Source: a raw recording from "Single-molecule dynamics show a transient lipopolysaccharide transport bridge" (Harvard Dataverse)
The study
The authors follow single dye-labelled subunits (LptA, B, C, D or E) of the machine that carries lipopolysaccharide from the inner to the outer membrane of bacteria (inferred to be live Escherichia coli), under several perturbations with controls.

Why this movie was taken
It is one of several tracking recordings of labelled LptA, the periplasmic subunit, in cells carrying arabinose-inducible extra wild-type LptC. Here arabinose was added, according to the file name (concentration unknown); uninduced movies are the control. Yellow to white is LptA (tag and dye unknown) in TIRF, which lights only the cell side next to the coverslip. Blue is one inverted phase-contrast still taken about 26 s earlier and repeated in every frame, so it cannot show change and may be offset. 150 frames, 0.10 s apart, 0 to 15.2 s, are the start of a 51 s recording. The field is a spot-rich 30.7 µm crop (0.080 µm per pixel), smoothed, background-subtracted, with fixed contrast and no bleach or drift correction. Brightness and spot counts are not comparable between movies. Spots may also vanish by bleaching, blinking or leaving the lit zone; some may be dye on the glass. No stimulus is recorded during the movie.

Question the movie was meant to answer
Where are LptA spots in cells induced for extra LptC, and how, if at all, do they move or change over time?

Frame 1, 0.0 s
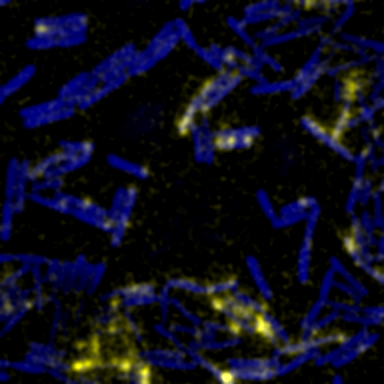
Gram-negative cells such as E. coli continually move lipopolysaccharide from the inner membrane, where it is made, to the outer surface. In the established model, LptB2FG uses ATP to extract the lipid and passes it to membrane-anchored LptC. It then slides along a periplasmic LptA bridge to LptD/E in the outer membrane. LptA is soluble, so it should be held nearly still when docked at both ends and move faster when free or attached only to LptC. Extra wild-type LptC, which arabinose should have induced here, could offer LptA more inner-membrane docking sites, or draw it away from complete bridges. Following the spots can test how firmly LptA is held.

At the start, labelled LptA is unevenly distributed among cells. Many rods carry little signal, while one short rod near the centre holds separate bright foci and a neighbouring cell group has signal along much of its length. Foci lie along cell bodies and at some ends, so LptA is not confined to the poles. The brightest patches, in crowded groups, fit the cell outlines poorly and may include overlapping cells, damaged cells or dye on glass. Each focus could be one molecule or several, and a single frame cannot separate bridge-bound from mobile LptA.

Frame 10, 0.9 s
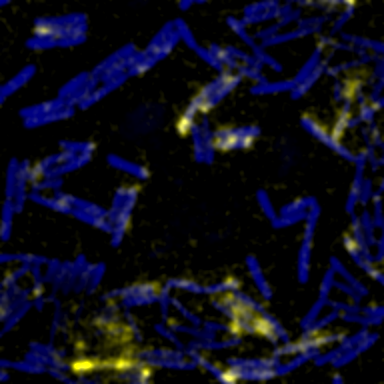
LptA appears to be in at least two states: some is held in place for most of a second, while some redistributes within tenths of a second. The focus at the tip of the curved cell near the centre strengthens by about 0.4 s and stays there, and the brightest foci in the lower crowded groups also hold position. By contrast, a focus at the edge of the bright lower cluster lasts to about 0.3 s and then fades into the surrounding signal, and another appears nearby at 0.4 s and is faint by 0.9 s. In the short central rod, LptA stays within the cell but its separate foci blur and regroup.

Freely diffusing periplasmic LptA should smear over much of a cell within a frame or two, so lasting foci suggest docking, perhaps in bridges or on LptC. Dye stuck to glass would also stay still, and blinking or bleaching could explain the brief foci. Overlapping molecules prevent me from tracing individual paths, so LptC's effect remains unresolved.

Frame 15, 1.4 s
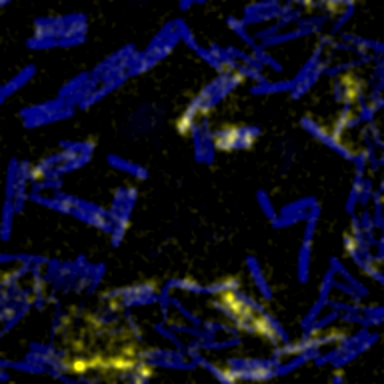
LptA keeps redistributing within individual cells while some foci stay put, which supports a mix of mobile and held protein. In the bright rod-shaped patch of the lower group, signal that was spread broadly at 0.9 s gathers toward both ends. The lower end is bright by 1.2 to 1.3 s, then eases, while a focus at the upper end builds from 1.2 s and is strong by 1.4 s. Because the signal rearranges along a rod outline, this patch is probably LptA in a cell rather than dye fixed to glass. Mobile LptA may be docking briefly, but chance crowding of several molecules would look the same.

The focus in the isolated upper cell group fades by about 1.1 s to a faint, spread signal, from release or from bleaching or blinking. The curved cell's tip focus has now lasted about 1 s, longer than free diffusion allows for one molecule. None of this yet shows whether LptC or a complete bridge is holding it.

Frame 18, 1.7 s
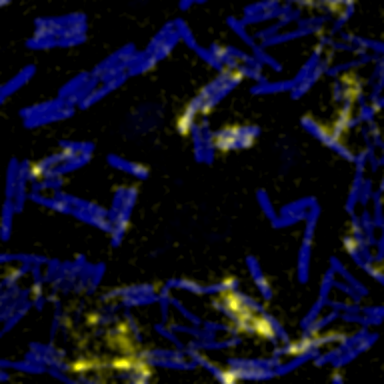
LptA continues to alternate between spread-out and concentrated states, and some of the concentrated spots now hold for several frames. In the rod-shaped patch of the lower group, the elongated signal near the upper end gives way at 1.5 s to one intense focus slightly inward, which stays put while dimming through 1.7 s. The opposite end brightens again by 1.6 to 1.7 s. Holding for about 0.2 s fits brief docking better than free diffusion, but this focus could be a neighbouring molecule brightening rather than one that moved.

In the crowded lower cluster, new foci emerge from diffuse signal at 1.5 to 1.6 s, while the bright line below them thins between its two brightest spots. Even there, LptA or its fluorescence is not wholly fixed. The focus at the end of a cell in the left-hand group strengthens in place, whereas the short central rod becomes more evenly filled. LptC or complete bridges could supply the docking sites; these frames cannot distinguish them.

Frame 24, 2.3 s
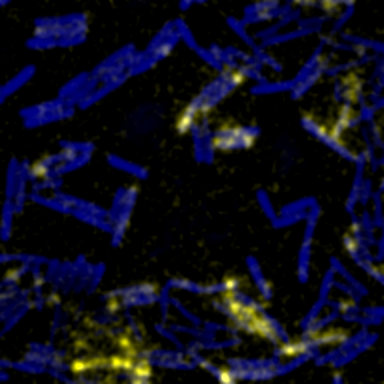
LptA is being held at some sites for longer than I suggested. In the rod-shaped patch of the lower group, the focus inward from the upper end dips at 1.8 s, then is strong again in the same place from 1.9 to 2.2 s before weakening at 2.3 s. About 0.7 s at one site argues for a docking site that keeps or recaptures LptA, although one blinking molecule or several overlapping ones could do the same. The patch's opposite end loses its concentrated signal over the interval, while the focus just beyond the upper end sharpens. I cannot tell whether any LptA passed between them.

Elsewhere, a focus emerges beside a cell left of this patch at 2.0 s and stays through 2.3 s, while the focus in the small isolated rod disappears. The bright line in the lower cluster refills, so its earlier thinning was reversible rather than steady bleaching. These lifetimes still fit either LptC docking or complete bridges.

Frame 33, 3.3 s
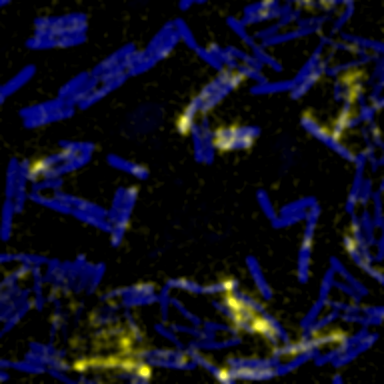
LptA stays concentrated near the patch's inward site, wavering in how tightly it is gathered rather than clearly leaving and returning. The focus is weaker at 2.4 and 2.9 s and strong at 2.7 and 3.3 s, but it never disappears, and by 3.3 s its peak lies about 0.4 µm nearer the upper end. That shift suggests slow movement of held LptA, or a neighbouring molecule taking over, more than repeated emptying of one fixed site. The opposite end is bright again by 3.3 s, and the focus just beyond the upper end holds throughout.

In the left-hand group, LptA at one cell end more than doubles between about 2.6 and 3.3 s in nearly the same place, as capture of further molecules would look, although unblinking would too. The curved cell's lower tip focus has lasted nearly 3 s, while the focus at its other end lasts to 3.1 s and then spreads along the cell. The focus left of the patch fades by 3.0 s, through release or dye loss. Cell ends may favour LptA, but curved membrane there can also concentrate signal, and LptC's role remains unresolved.

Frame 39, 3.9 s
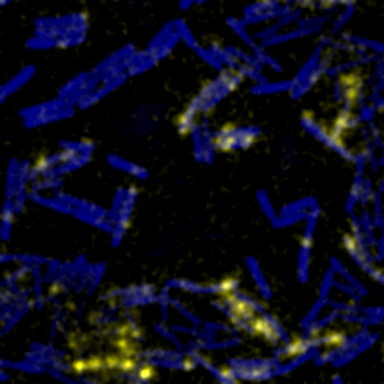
LptA is loosening from one of its steadiest sites while staying held at others. The curved cell's lower tip focus, nearly constant until now, dims from about 3.7 s and is weaker and drawn out along the cell by 3.9 s. This suggests that LptA's hold there is long but reversible, although bleaching of some molecules could leave the same fainter signal.

In a sparsely labelled rod right of centre, one LptA focus lasts throughout near mid-length, away from the visible ends. Long holding therefore does not require a pole, which weakens my idea that curved cell ends favour LptA. Background signal is low here, so crowding explains this focus less well, and it may be docked LptA.

In the lower cluster, the bright line resolves into a row of foci by 3.7 s that remain to 3.9 s, while the rod-shaped patch keeps flickering between spread and focal signal. None of this shows whether LptC alone or complete bridges hold LptA.

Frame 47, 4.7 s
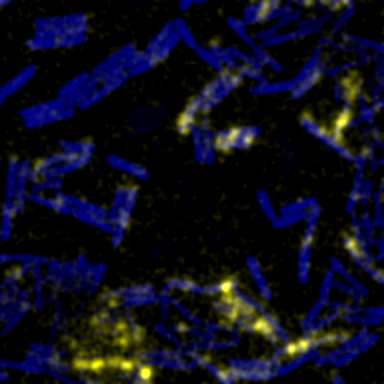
LptA is loosening and regathering at a site that had looked stable. In the curved cell, the lower tip focus that had loosened by 3.9 s is compact and bright again at 4.4 s and still strong at 4.7 s. Bleaching of every molecule there cannot explain the earlier dimming; recapture of LptA from the same cell, arrival of another LptA or blinking could.

In the sparse rod right of centre, the mid-length focus weakens from about 4.2 s but stays compact through 4.7 s, having shifted by about 0.4 µm along the cell. LptA there is still held, yet not rigidly fixed, as expected if its partner can itself move in the membrane.

Between the rod-shaped patch and its neighbour, the focus beyond the upper end persists and is strong at 4.7 s, about 3 s after it appeared, while the patch's inward focus has dispersed by 4.0 s and stays diffuse. LptA residence thus differs even between nearby sites, perhaps reflecting LptC-only versus bridge docking, but overlapping molecules or dye on glass could also contribute.

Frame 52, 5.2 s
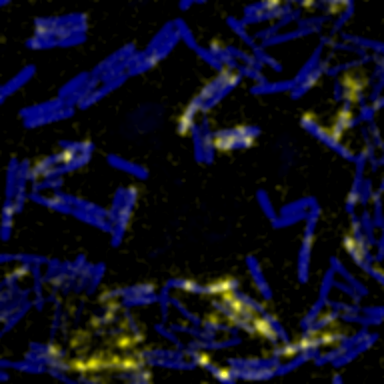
LptA foci appear along the thin cell while the one at its junction with the rod-shaped patch stays in place. From 4.8 s signal builds just inside the junction, becoming a separate focus by 5.0 s, and another focus farther along strengthens from 5.0 s. The junction focus keeps essentially its full brightness throughout, so these additions need not have come from it. Capture of LptA from elsewhere in the same periplasm, unblinking, or entry into the lit zone would all look like this. The junction site has now been occupied for more than 3 s, long enough to suggest docking rather than free diffusion.

Inside the patch, LptA concentrates again near the earlier inward site, showing that its dispersal was temporary. The curved cell's tip weakens again, so its recovery was brief too.

Elsewhere, the brightest focus, beside the lower line, falls to background within about 0.3 s, by 5.0 s, without visible spreading nearby. Loss that abrupt is what bleaching, blinking or leaving the lit zone would give, although very fast release cannot be excluded. LptC-only and full-bridge docking still cannot be separated.

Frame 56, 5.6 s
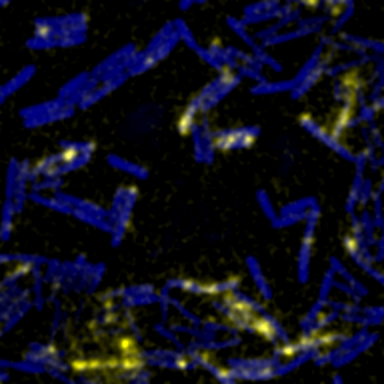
LptA signal is lost abruptly from a long-held site in the thin cell. Where this cell meets the rod-shaped patch, the focus that had stood since about 1.6 s is still at full brightness at 5.3 s and falls to the surrounding level by 5.5 s. A hold of almost 4 s ending within two frames fits one binding or dye-loss event better than gradual loosening. The foci farther along the cell were already present and do not brighten at that moment, so nothing shows that LptA passed to them.

In the left-hand group, LptA collects strongly at one cell position, more than doubling between 5.1 and 5.6 s. This is the clearest new gathering in this interval, by capture, unblinking or entry into the lit zone.

The curved cell's lower tip is compact again by 5.5 to 5.6 s, its second recovery, which strengthens the case for a recurrent holding region. In the sparse rod, the mid-length focus, faint around 5.0 to 5.3 s, brightens again by 5.6 s. LptA in the isolated upper group concentrates from about 5.2 s as well. Repeated gathering fits docking, but whether on LptC or in complete bridges remains unknown.

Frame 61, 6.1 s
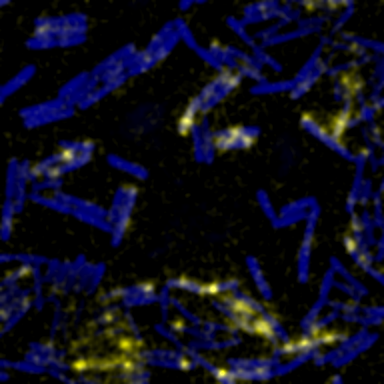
Held LptA is creeping along the thin cell above the rod-shaped patch. The focus farther from the patch shifts by about 0.3 to 0.4 µm away from it between 5.6 and 6.1 s, remaining a recognisable focus, while the inner one stays within about 0.2 µm and is brightest at 6.1 s. LptA free in the periplasm would have crossed much of the cell in that time, so this slow movement fits LptA attached to something that itself moves in the membrane. A small shift of the cell is not excluded, because the cell outline is a single earlier image.

In the thin cell left of the patch, a focus forms at one end at 6.0 to 6.1 s out of faint signal along the cell, as mobile protein docking would. Another focus emerges among the dark crossing cells by 5.9 s and persists; it could be newly captured, unblinking or entering the lit zone.

The sparse rod's mid-length focus becomes faint, and the isolated upper group's focus dims to about half but remains. LptC-only and bridge docking remain inseparable.

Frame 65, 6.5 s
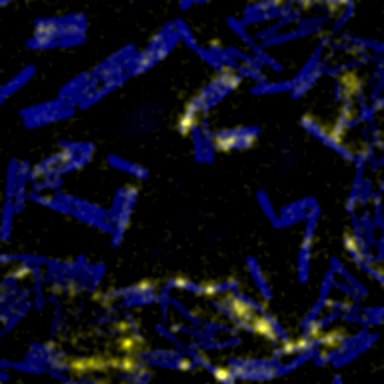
LptA in the thin cell above the rod-shaped patch occupies two foci a little over 2 µm apart, and both creep slowly along the cell, by about 0.2 µm each from 6.1 to 6.5 s. The outer one has shifted about 0.6 µm since 5.3 s. Docked LptA can therefore remain concentrated while its holder wanders, as an inner-membrane partner might; a small shift of the whole cell would also move both foci the same way. Their brightness varies from frame to frame, but for spots this weak such variation is close to measurement scatter and gives no evidence that they exchange LptA.

The focus that appeared at the near end of the thin cell left of the patch persists. In the patch, LptA is tight near the inward site at 6.2 s and looser from 6.3 s. In the short central rod, LptA is gathered more into one half by 6.5 s, while in the left-hand group its focus gives way to faint signal along the cell, consistent with release or dye loss.

The focus among the dark crossing cells fades in place without visible spreading, so dye loss is as likely there. The curved cell's tip stays occupied. LptC's contribution remains unresolved.

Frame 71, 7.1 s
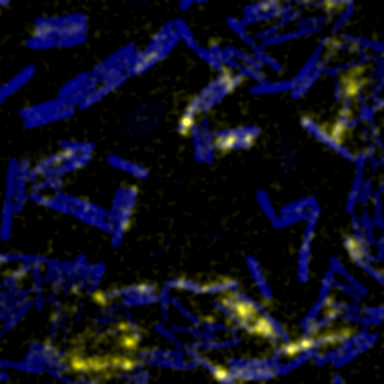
LptA in the thin cell above the rod-shaped patch goes from being held to spread out. The inner focus remains bright through 6.9 s while creeping a further 0.3 µm or so away from the patch, then weakens at 7.0 s and is drawn out along the cell by 7.1 s, when the outer focus is also weaker. Signal still fills the cell, so release of LptA is possible, but other molecules already there could leave the same spread after dye loss.

In the thin cell left of the patch, LptA also gathers at the far end from about 6.6 s, so both ends of that cell now carry a focus. The two together suggest at least two separately held molecules or groups of LptA in one periplasm.

Below the patch, two neighbouring foci give way to one strong focus from 6.7 to 7.0 s; the second returns about 1 µm away at 7.1 s, while the first persists. Recapture from LptA along the adjoining cell is plausible, but no molecule is seen moving between the sites.

Inside the patch, LptA is looser at the inward site at 7.0 s and concentrated there again by 7.1 s. The curved cell's tip remains occupied. Whether LptC alone or complete bridges set these different holding times remains unresolved.

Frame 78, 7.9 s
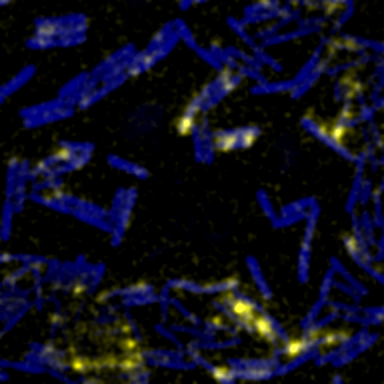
LptA in the rod-shaped patch shifts from flickering to a steadier hold. The inward focus is compact from 7.2 s and still strong at 7.9 s, about as long as its longest earlier stay. It is not quite stationary: its peak lies about 0.4 µm nearer the upper end by 7.7 s than at 7.1 s. The opposite end remains occupied and tightens into a second clear focus about 2.5 µm away by 7.7 s, while the signal between them thins. Mobile LptA docking at both sites would do this, but overlapping molecules could also mimic a steady hold.

Below the patch, the outer of the two neighbouring foci is lost by 7.3 s, as signal strengthens along the adjoining cell, consistent with release. That signal then weakens while the remaining focus persists and is brightest at 7.9 s. Recapture could contribute, but no molecule is seen crossing. In the thin cell left of the patch, both ends still carry LptA.

In the upper right group, a broad bright area fades from about 7.5 s without a traceable destination, so dye loss is as likely as release. The curved cell's tip stays occupied. Two strong sites in one rod still do not show whether LptC or complete bridges hold LptA.

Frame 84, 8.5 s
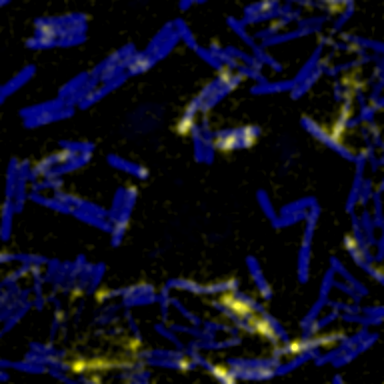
LptA gains a second focus in the rod-shaped patch while its inward hold continues. From 8.4 to 8.5 s a separate focus builds near the upper end, about 1 µm from the inward one, and the inward focus keeps its full brightness. What could pass for stretching is therefore better read as extra LptA gathering alongside, by capture or unblinking, than as the inward site losing its hold. That site has now been continuously occupied for more than 1 s, and the opposite end stays filled too.

In the lower cluster, the focus at one end of the bright line, present since the start, falls to a low level within about 0.2 s at 8.0 to 8.1 s, with no spreading nearby; dye loss is at least as likely as release.

In the small isolated rod, LptA brightens at one end from 8.0 s and is still there at 8.5 s. Low background makes crowding a weaker explanation, and capture of mobile LptA is plausible, though unblinking would look similar. In the thin cell left of the patch both end foci remain, the near one dimming slightly as the far one strengthens by 8.5 s, but no molecule is seen crossing.

The focus below the patch persists. Holds longer than 1 s still do not separate LptC docking from complete bridges.

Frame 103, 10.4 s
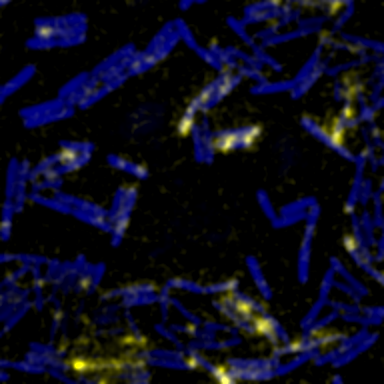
Held LptA creeps along the thin cell left of the rod-shaped patch, and then both of that cell's foci are lost. The far-end focus moves inward by roughly 0.7 µm, from 8.5 to 9.7 s, staying a distinct spot, while the near end dims to 9.0 s, brightens again at 9.2 to 9.8 s and drops to faint signal at about 10.0 s. Because the two foci are present together, this is not LptA shifting from one end to the other. Movement this slow fits LptA attached to a mobile membrane partner better than soluble LptA. In other E. coli work, the inner-membrane protein TonB stayed within about 0.27 µm and the outer-membrane protein FepA within about 0.18 µm of a centre (PMC5147803), so this focus wandered farther than a tightly confined anchor would allow, unless the cell shifted or several molecules took over in turn.

In the patch, the inward focus stays strong to 9.0 s, a hold of nearly 2 s, then loses over a third of its brightness in one frame at 9.1 s. Weaker LptA regathers by 10.0 s about 0.4 µm closer to the opposite end, which stays occupied throughout. The focus below the patch also creeps slightly and is weaker by 10.4 s. LptC-only and bridge docking remain unseparated.

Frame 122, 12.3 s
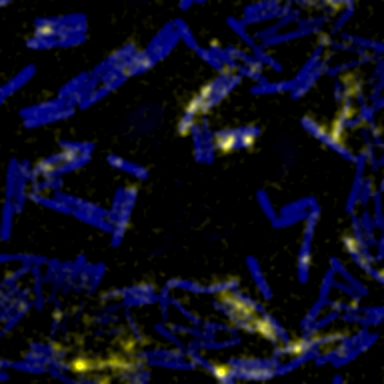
LptA gathers into new foci along the curved cell. From about 11.3 s two foci build on its body, roughly 1.8 and 3.2 µm from the lower tip, and they are still there at 12.3 s. The tip focus is weak at 11.0 s, bright at 11.8 s and weak again by 12.3 s, so LptA at the tip was not simply transferred to the body: the body foci were already forming before the tip's last peak. Capture from a mobile pool, unblinking or entry into the lit zone could all add them.

In the rod-shaped patch, LptA stays at both of its usual regions. The inward focus is tight at 11.4 s and the opposite end peaks at 11.7 s; both are clear at 12.2 s, and the broader signal at 12.3 s is too brief to count as release.

Below the patch, the focus that was weak at 10.4 s is strong again by 11.0 s in about the same place and stays to 12.3 s; recapture, unblinking or arrival of another LptA could do this.

In the sparse rod right of centre, a focus appears by about 11.8 s, toward one end rather than at the earlier mid-length position, and remains at 12.3 s. Sites are refilled while their occupants come and go, as either LptC or bridge docking would allow.

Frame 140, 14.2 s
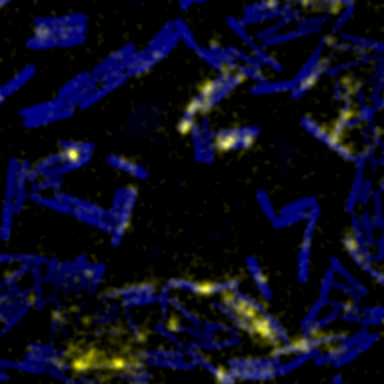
LptA gathers at mid-length in the thin cell above the rod-shaped patch. Signal near the patch end at 12.3 s becomes a broad mid-cell band by 13.0 s and a compact focus at 13.3 s; this dims and loosens by 13.9 s, then is strongest at 14.2 s in nearly the same place. LptA repeatedly captured from a mobile pool in this cell would do this, although overlap or unblinking could too. The left-hand group supports capture more clearly: as a focus builds near one cell end from 13.6 s, signal toward the other end thins.

The curved cell's tip is compact again from 13.3 s, so its latest loosening was also reversible. In the sparse rod, LptA spreads faintly along the cell by 13.0 s, making that hold brief. Just beyond the patch's lower end, a focus lasting to 13.3 s ends drawn out along the crossing cell, consistent with release. LptC-only and bridge docking remain inseparable.

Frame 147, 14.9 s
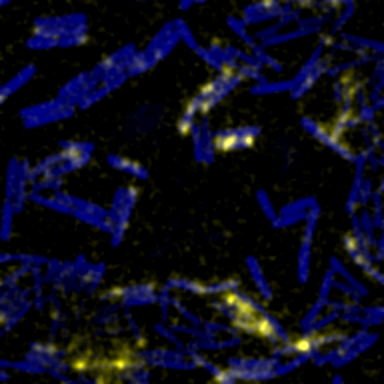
LptA signal is lost from sites that had held it while new foci form nearby. In the bottom group, the bright focus at one cell end, strong for several seconds, falls to about half by 14.4 s and stays weak. In the thin cell above the rod-shaped patch, the mid-length focus stretches at 14.3 s, weakens from 14.4 s and leaves only faint signal along the cell by 14.9 s. The left-hand group's focus loosens similarly from about 14.5 s. Release is plausible, but LptA already spread in these cells could leave the same faint signal after dye loss.

In the cell crossing the patch's lower end, LptA drawn out at 14.2 s gathers from 14.3 s into a focus that is intense from 14.7 s, about 0.4 to 0.5 µm from where the earlier one ended. It may be the same LptA regathered or a neighbouring molecule. Within the patch, LptA builds near the upper end while the lower end stays occupied. The focus among the dark crossing cells fades in place, which dye loss explains equally well.

Across the recording, LptA holds range from tenths of a second to several seconds, and a few foci persist throughout. Whether extra LptC changes those holds needs tracked molecules and the uninduced control.

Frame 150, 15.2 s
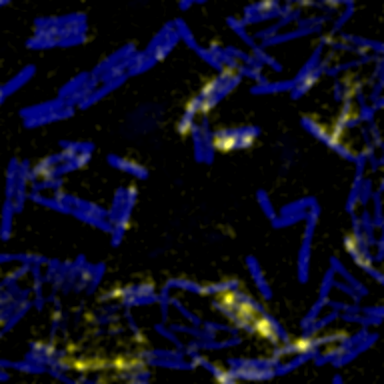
LptA in the upper half of the rod-shaped patch occupies two neighbouring foci whose brightness changes from frame to frame. The upper-end focus weakens at 15.0 s as the inward one, about 1.5 µm away, becomes intense; both are bright at 15.1 s, and at 15.2 s the upper is strong while the inward has softened. Both have been visible since about 14.5 s, so this is changing brightness at two occupied sites, from docking, release, overlap or blinking, rather than one molecule jumping 1.5 µm in 0.1 s. It says nothing against a firm bridge at either site. The opposite end stays filled.

In the cell crossing the patch's lower end, LptA stays in its new focus, giving a hold of about 0.5 s that is beginning to dim. In the left-hand group, the focus that had loosened spreads out, and signal builds toward the opposite cell end by 15.2 s, consistent with release and recapture, though no molecule is seen crossing. The curved cell's tip remains occupied, more weakly. This clip ends with LptA still turning over, and LptC's effect needs the uninduced control.

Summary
E. coli carries lipopolysaccharide across its periplasm on LptA, which is soluble when free and should slow down when docked to LptC at the inner membrane or built into a bridge to LptD/E. Here LptA was present as compact foci on top of signal spread along cells. Some foci lasted the whole 15 s, others several seconds or tenths of a second. Several held foci crept: in the thin cell above the rod-shaped patch two moved about 0.6 µm between 5.3 and 7.1 s, in the thin cell left of the patch one moved about 1 µm from 6.6 to 9.7 s, and the focus below the patch moved about 0.6 µm from 6.5 to 13 s. Many holds ended abruptly: the focus at the junction of the thin cell and patch stood from 1.6 to 5.4 s and vanished within about 0.2 s, and the patch's inward focus, strong from 7.1 to 9.0 s, lost over a third of its brightness in one frame. Abrupt endings fit bleaching, blinking or a single unbinding event, and this movie cannot tell them apart. Capture from a mobile pool is plausible but no molecule was followed doing it.

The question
Partly. LptA foci lie along cell bodies and at some ends, in only some cells; many neighbours stay nearly dark. Foci brighten, fade or creep; none is seen crossing a cell. Brightness changes of weak foci from one frame to the next are mostly measurement scatter. Overlap, blinking and bleaching leave bound fractions and true dwell times unmeasured.

This movie alone cannot show what extra LptC does, but comparison gives a hint. On-cell foci lasting about 1 s or more wandered at about 0.01 µm²/s here and in three other induced movies (medians 0.009 to 0.015), while in two uninduced movies they showed no measurable wandering (medians at or below 0.0002). Only 42 and 26 such foci came from the uninduced movies, crowding in the induced ones can mix up neighbouring molecules, and LptC levels are not shown, so this is suggestive only.

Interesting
Creeping foci are the clearest sign that held LptA is not always fixed. In other work, the outer-membrane protein FepA stayed within about 0.18 µm and the inner-membrane protein TonB within about 0.27 µm of a centre (PMC5147803), so moves of 0.6 to 1 µm argue against an immobile anchor. My guess is LptA carried on extra LptC not joined to LptD/E. I am fairly sure of the creep, much less of its cause; slight cell movement or molecules taking over in turn are not excluded. Imaging cell outlines during tracking, with LptC mutants that cannot bind LptA, would test this.

LptA recurs near the same places, notably the curved cell's tip and the patch's inward region. The inward peak wandered over roughly 1 µm between occupancies, so these are regions, not proven single docking sites. Two-colour imaging with LptC or LptD, sparser labelling, and fixed cells as a blinking control would help.

Bright and dark rods lie side by side throughout. That difference is clear, but its cause is not: LptA amount, dye entry through the outer membrane, or cell damage. Total LptA staining after permeabilisation, with a viability dye, would separate these.

